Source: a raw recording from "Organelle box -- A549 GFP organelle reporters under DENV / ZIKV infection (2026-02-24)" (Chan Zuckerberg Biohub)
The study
Live A549 human lung adenocarcinoma cells, each well carrying one GFP-tagged organelle marker, were imaged in 3D every 6 h on a spinning-disk confocal, uninfected (two replicate wells) or infected with dengue or Zika virus.

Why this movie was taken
It is one of many fields collected to compare organelles across these conditions; for this marker there are 9 dengue, 9 Zika and 17 uninfected fields. It was not chosen for what it shows and may be uneventful. Left: GFP-TOMM70 (mitochondrial outer membrane), a maximum projection that may not span the cells' whole depth, gamma 0.7, fixed contrast; the brightest parts can saturate. Right: the same field in label-free phase, one plane. Scale 0.352 µm per pixel. Only 4 frames, at 0, 6, 12 and 18 h after the first; filming began a few hours after virus was added (exact delay and dose not given). No channel reports which cells are infected. Cells can move, divide or detach unseen between frames. Bleaching, drift and focus are uncorrected. Fields of one well may overlap and are not independent replicates.

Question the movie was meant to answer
Do the distribution, shape or brightness of the mitochondrial marker, or the cells' number and appearance in phase, change over 18 h in a dengue-infected well, and if so when and in which cells?

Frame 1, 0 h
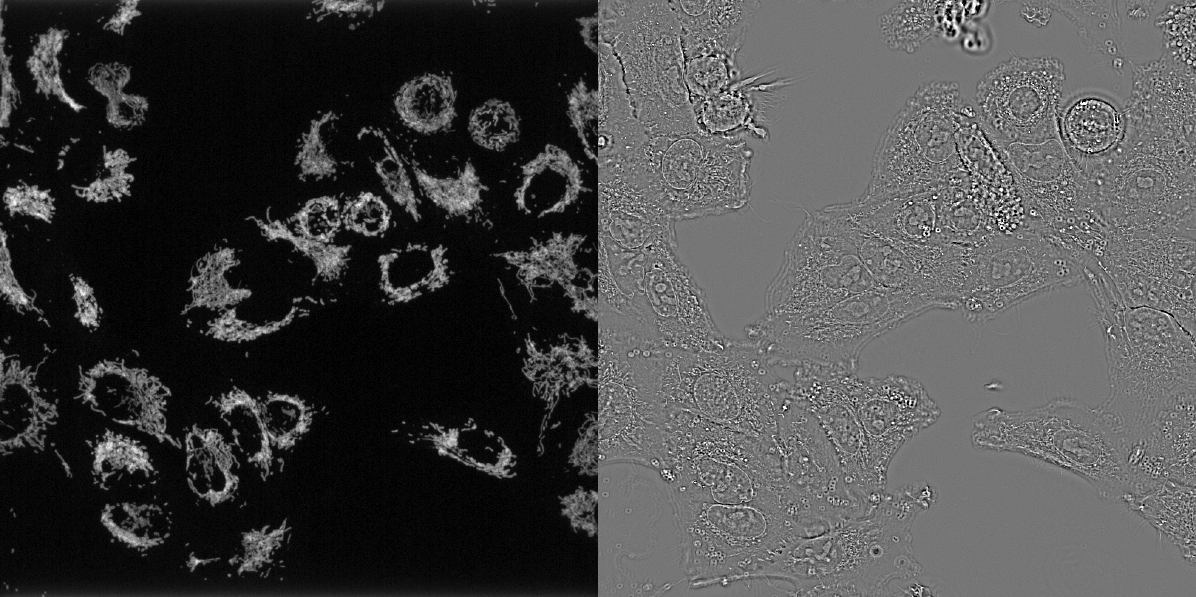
These A549 lung carcinoma cells carry GFP on TOMM70, an outer-membrane receptor that helps import proteins made in the cytosol, so the signal outlines the mitochondria. Mitochondria normally move along microtubules and keep fusing and dividing, and the balance sets whether they form long tubules or short pieces. Dengue virus replicates on remodelled ER membranes. In other work it has been reported both to elongate mitochondria while disrupting their ER contacts [PMC7920353], with NS4B and reduced DRP1 activity implicated, and to impair fusion in A549 cells by cleaving mitofusins [PMC4696832]. TOMM70 also helps relay antiviral signalling from MAVS [PMC7583919]. The experiment asks whether infection visibly shifts this organelle or costs the well cells.

A few hours after virus was added, most cells look healthy and the culture is dividing: they lie spread in connected islands with clear nuclei. Their mitochondria wrap the nucleus or gather on one side, with thin tubules reaching outward; several cells hold long, interwoven threads, while others have shorter, denser pieces. This variety is already present, so it cannot be assigned to infection. One smooth cell at upper right has rounded up with mitochondria spread through its cytoplasm, probably for mitosis. At upper left, two rounded cells on retraction fibres share an hourglass of dim, fine mitochondrial threads, probably daughters finishing cytokinesis. One cell is very granular but keeps tubular mitochondria, as granular cells in uninfected wells do, so it need not be dying; the dark, refractile bodies at the upper edge are probably cell remains.

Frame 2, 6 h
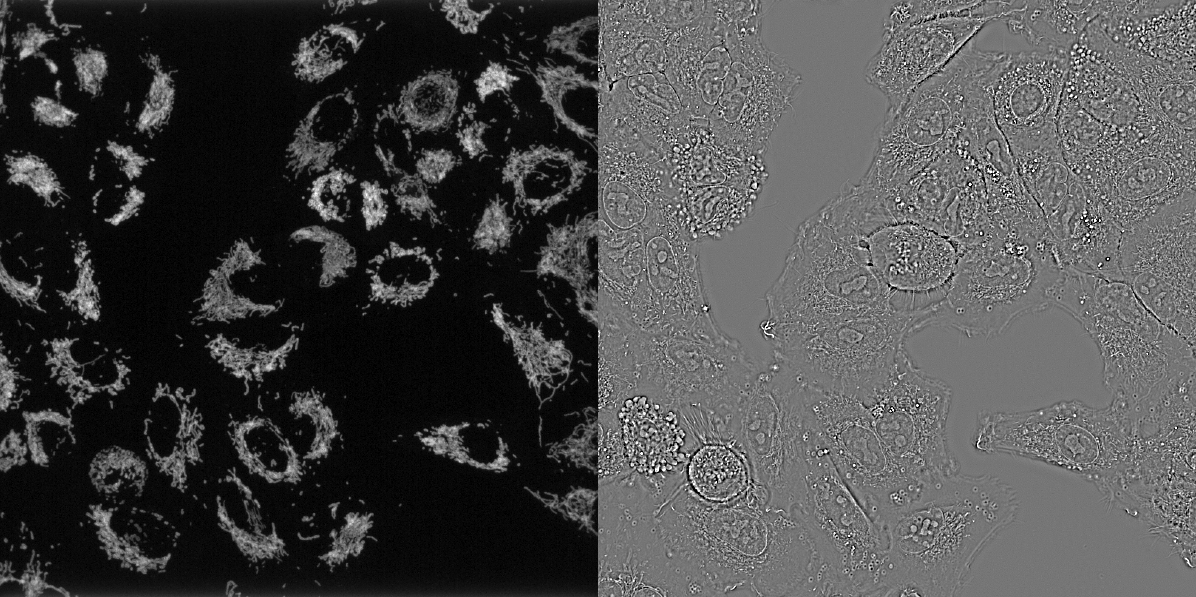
The cells keep growing and show no shared mitochondrial response: there are more of them in the field, by division, migration or both, and cells now cover about 80% of it instead of 69%. The earlier round cell is gone and flat cells with compact mitochondria occupy its place, which fits a completed mitosis. The joined pair at upper left is also replaced by flat cells. A new round cell at lower left, with mitochondria scattered through its cytoplasm and thin retraction fibres anchoring it, is probably dividing. In the central island, a rounded cell with a smooth, dense mitochondrial crescent, retraction fibres and no clear nuclear outline could be entering or leaving division, or simply contracting.

TOMM70 still marks threads and short tubules around or beside the nucleus, with no clear field-wide fragmentation, elongation or brightness shift. Two central neighbours that appear to be the same cells keep their crescent-shaped networks.

The dark bodies at the upper edge are gone and the earlier granular cell has flattened or moved. Granular cells now lie on the left: an attached pair, each with a nucleus and its own mitochondrial crescent, and one contracted cell studded with refractile blebs or vesicles. The contracted cell still holds an unfragmented mitochondrial network, so it may be contracting or blebbing rather than dying. Uninfected wells contain similar granular cells, so infection is not needed to explain them.

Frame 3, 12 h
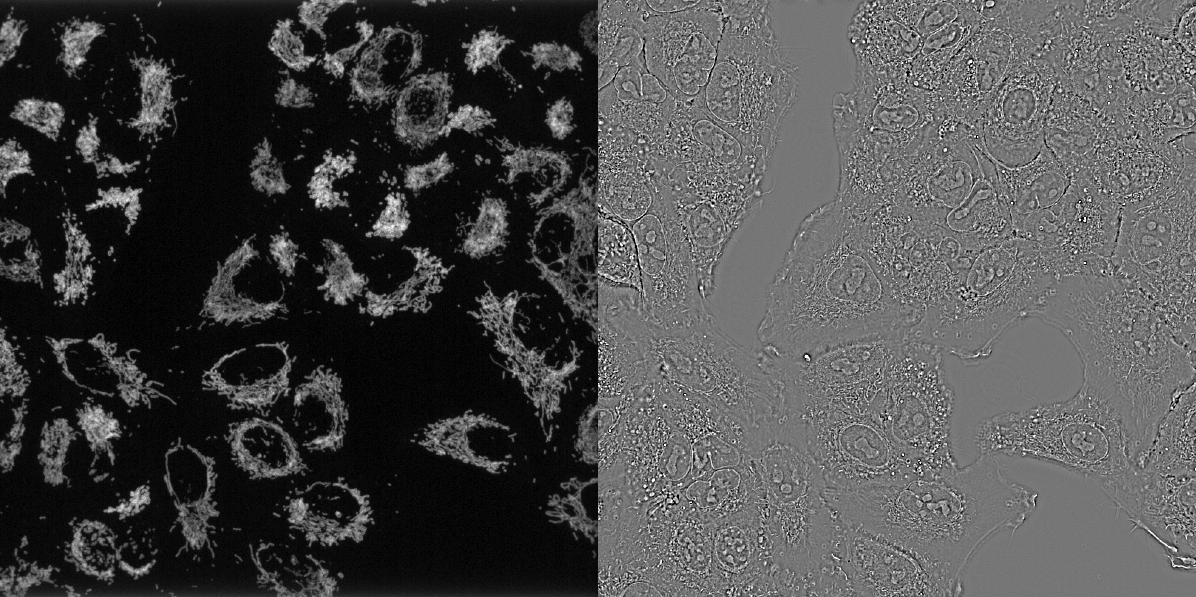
The culture keeps expanding, with no sign of cell loss. Cells fill more of the field, about 85%, and the channel between the islands has narrowed. The round cell at lower left is gone, and adherent cells with clear nuclei and separate mitochondrial rings and crescents lie nearby, which fits a completed division. The contracted central cell has also gone; two compact networks near its place could be daughters, but six-hour gaps leave lineage uncertain. The granular cells on the left appear to have recovered. Where the attached pair lay, two compact networks and two clear nuclei remain in flat cytoplasm, and a spread cell with compact mitochondria and a few residual granules occupies the place of the contracted cell. Their granularity was therefore probably a passing state, such as blebbing or contraction, not death.

Mitochondria change cell by cell. Of the two central neighbours, the upper keeps its threaded crescent, while the lower turns its crescent of short tubules into a ring with long threads around the nucleus. Longer threads also appear in a cell to its left, whereas others keep short, compact pieces. More fusion, less fission or simple spreading could explain this; NS4B-driven elongation is possible, but without an infection marker it cannot be separated from cell-cycle and shape differences.

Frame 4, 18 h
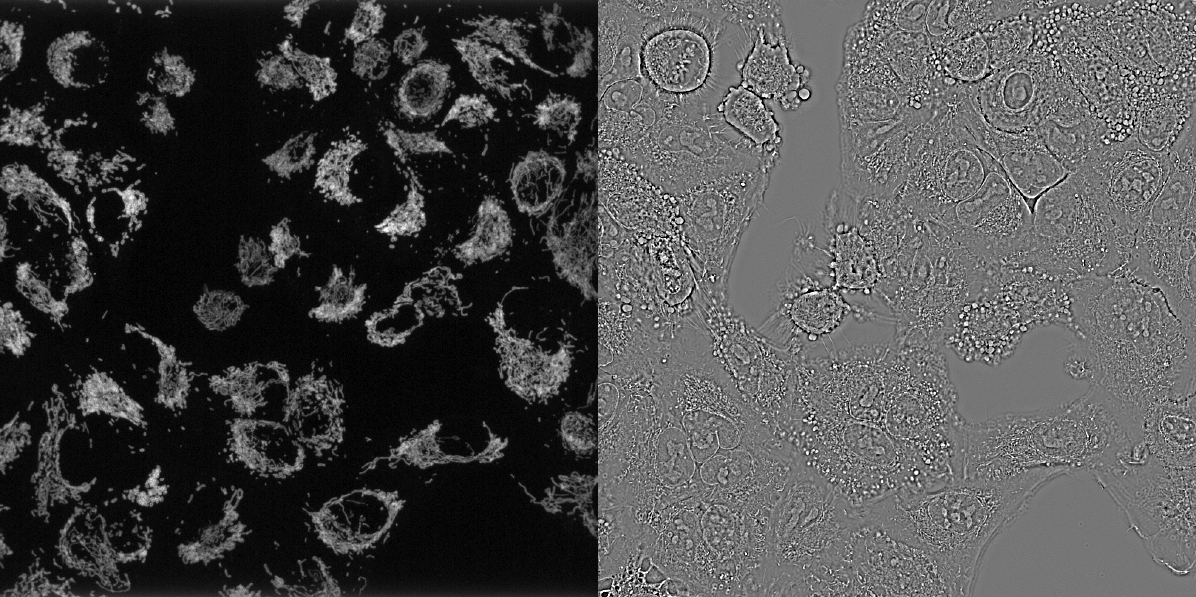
Cells continue to divide without visible mass loss, although their number rises little in this interval. The upper central neighbour's spread body and threaded crescent are gone; nearby lie two small, rounded cells with retraction fibres and similarly dim, finely threaded mitochondria, probably daughters still respreading. At upper left, another blebbed pair could also be newly divided, though blebbing can signal stress, and a smooth round cell beside it is probably mitotic. Two small, dim, rounded networks in the upper island may be a further pair.

Mitochondria still show no common response. The lower neighbour's open ring has become a lopsided network, so its elongation at 12 h does not look like a lasting viral effect. A cell near the lower edge instead gains long threads across its nuclear region, while several on the left keep short, beaded pieces.

Refractile droplets or blebs have become more prominent in several cells, notably at upper right, at the left edge and beside the central gap. Bright refractile spots rise about threefold from 12 h even with the most obvious rounded cells left out. Uninfected wells and other dengue fields also contain such cells, and those dengue fields show a smaller rise, so this is not a clear sign of infection. Lipid droplets, vacuoles, blebbing or infection stress could explain them, as could focus. Most cells remain attached, so no widespread killing is visible by 18 h.

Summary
Mitochondria in these A549 cells form a network shaped by fusion, fission and microtubule transport. TOMM70 marks their outer membrane and helps import proteins; in other work dengue has been reported both to elongate such networks [PMC7920353] and to impair their fusion [PMC4696832]. At 0 h most cells were spread and attached, already ranging from long threads to short pieces; one round cell was probably mitotic and a joined pair was probably finishing division. By 6 h flat cells had replaced these and another had rounded at lower left, while granular cells appeared on the left. By 12 h the islands had filled in, flat cells occupied the granular cells' places, and one central cell had turned a crescent of short tubules into a threaded ring. By 18 h that ring was lopsided. Its upper neighbour, followed since 0 h, was replaced by two small rounded cells, probably daughters. Refractile droplets or blebs had become more prominent in several cells. Growth outweighed visible loss, and mitochondria changed cell by cell.

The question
Partly. Cell number in the field clearly rises between 0 and 12 h, covered area grows from about 69% to 88% over 18 h, and most cells remain attached, so the movie shows no widespread killing. Individual mitochondria change shape, most clearly from 6 to 12 h and again by 18 h, but no field-wide fragmentation, elongation or brightness shift appears; mean TOMM70 signal falls only about 6%, within the drift of other fields. Cell appearance changes mainly at 18 h, with more droplets or blebs and several rounded cells, some probably dividing. Uninfected fields of the same experiment also expand and contain mitotic, blebbed and granular cells. The 18 h rise in refractile spots is larger here than in two other dengue fields, so it is not a consistent response of the well. The movie cannot say whether dengue caused any of this: infected cells are unmarked, and infection may be sparse or too early for visible damage.

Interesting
1. The cell beside the central gap is blebbed or droplet-rich at 18 h, yet its mitochondria appear as loops and long threads, after short-tubule rings at 0 and 6 h and an open crescent of tubules at 12 h. Contraction, stress-induced fusion or NS4B-driven elongation could explain this. Confidence is moderate for the shape, low for the cause and for its identity across gaps. Granular cells in this and an uninfected field gave way to spread cells within 6 h, so it may not be dying. Stain lipid and dengue NS3, and image every few minutes with a death dye.

2. Cells packed in the upper island at 12 h mostly hold compact, one-sided mitochondria, while several more spread cells have open threaded rings. Crowding may restrict spreading and transport, though a thicker cell also looks denser in projection. Confidence is low to moderate. Measure networks in 3D against local density in uninfected wells.

3. One upper-island cell appears to keep a nearly closed mitochondrial ring throughout, without visible division. It could be arrested, slow-cycling or enclosed by a neighbour. Confidence is moderate for persistence, low for explanation. Test with a cell-cycle reporter and a membrane stain.

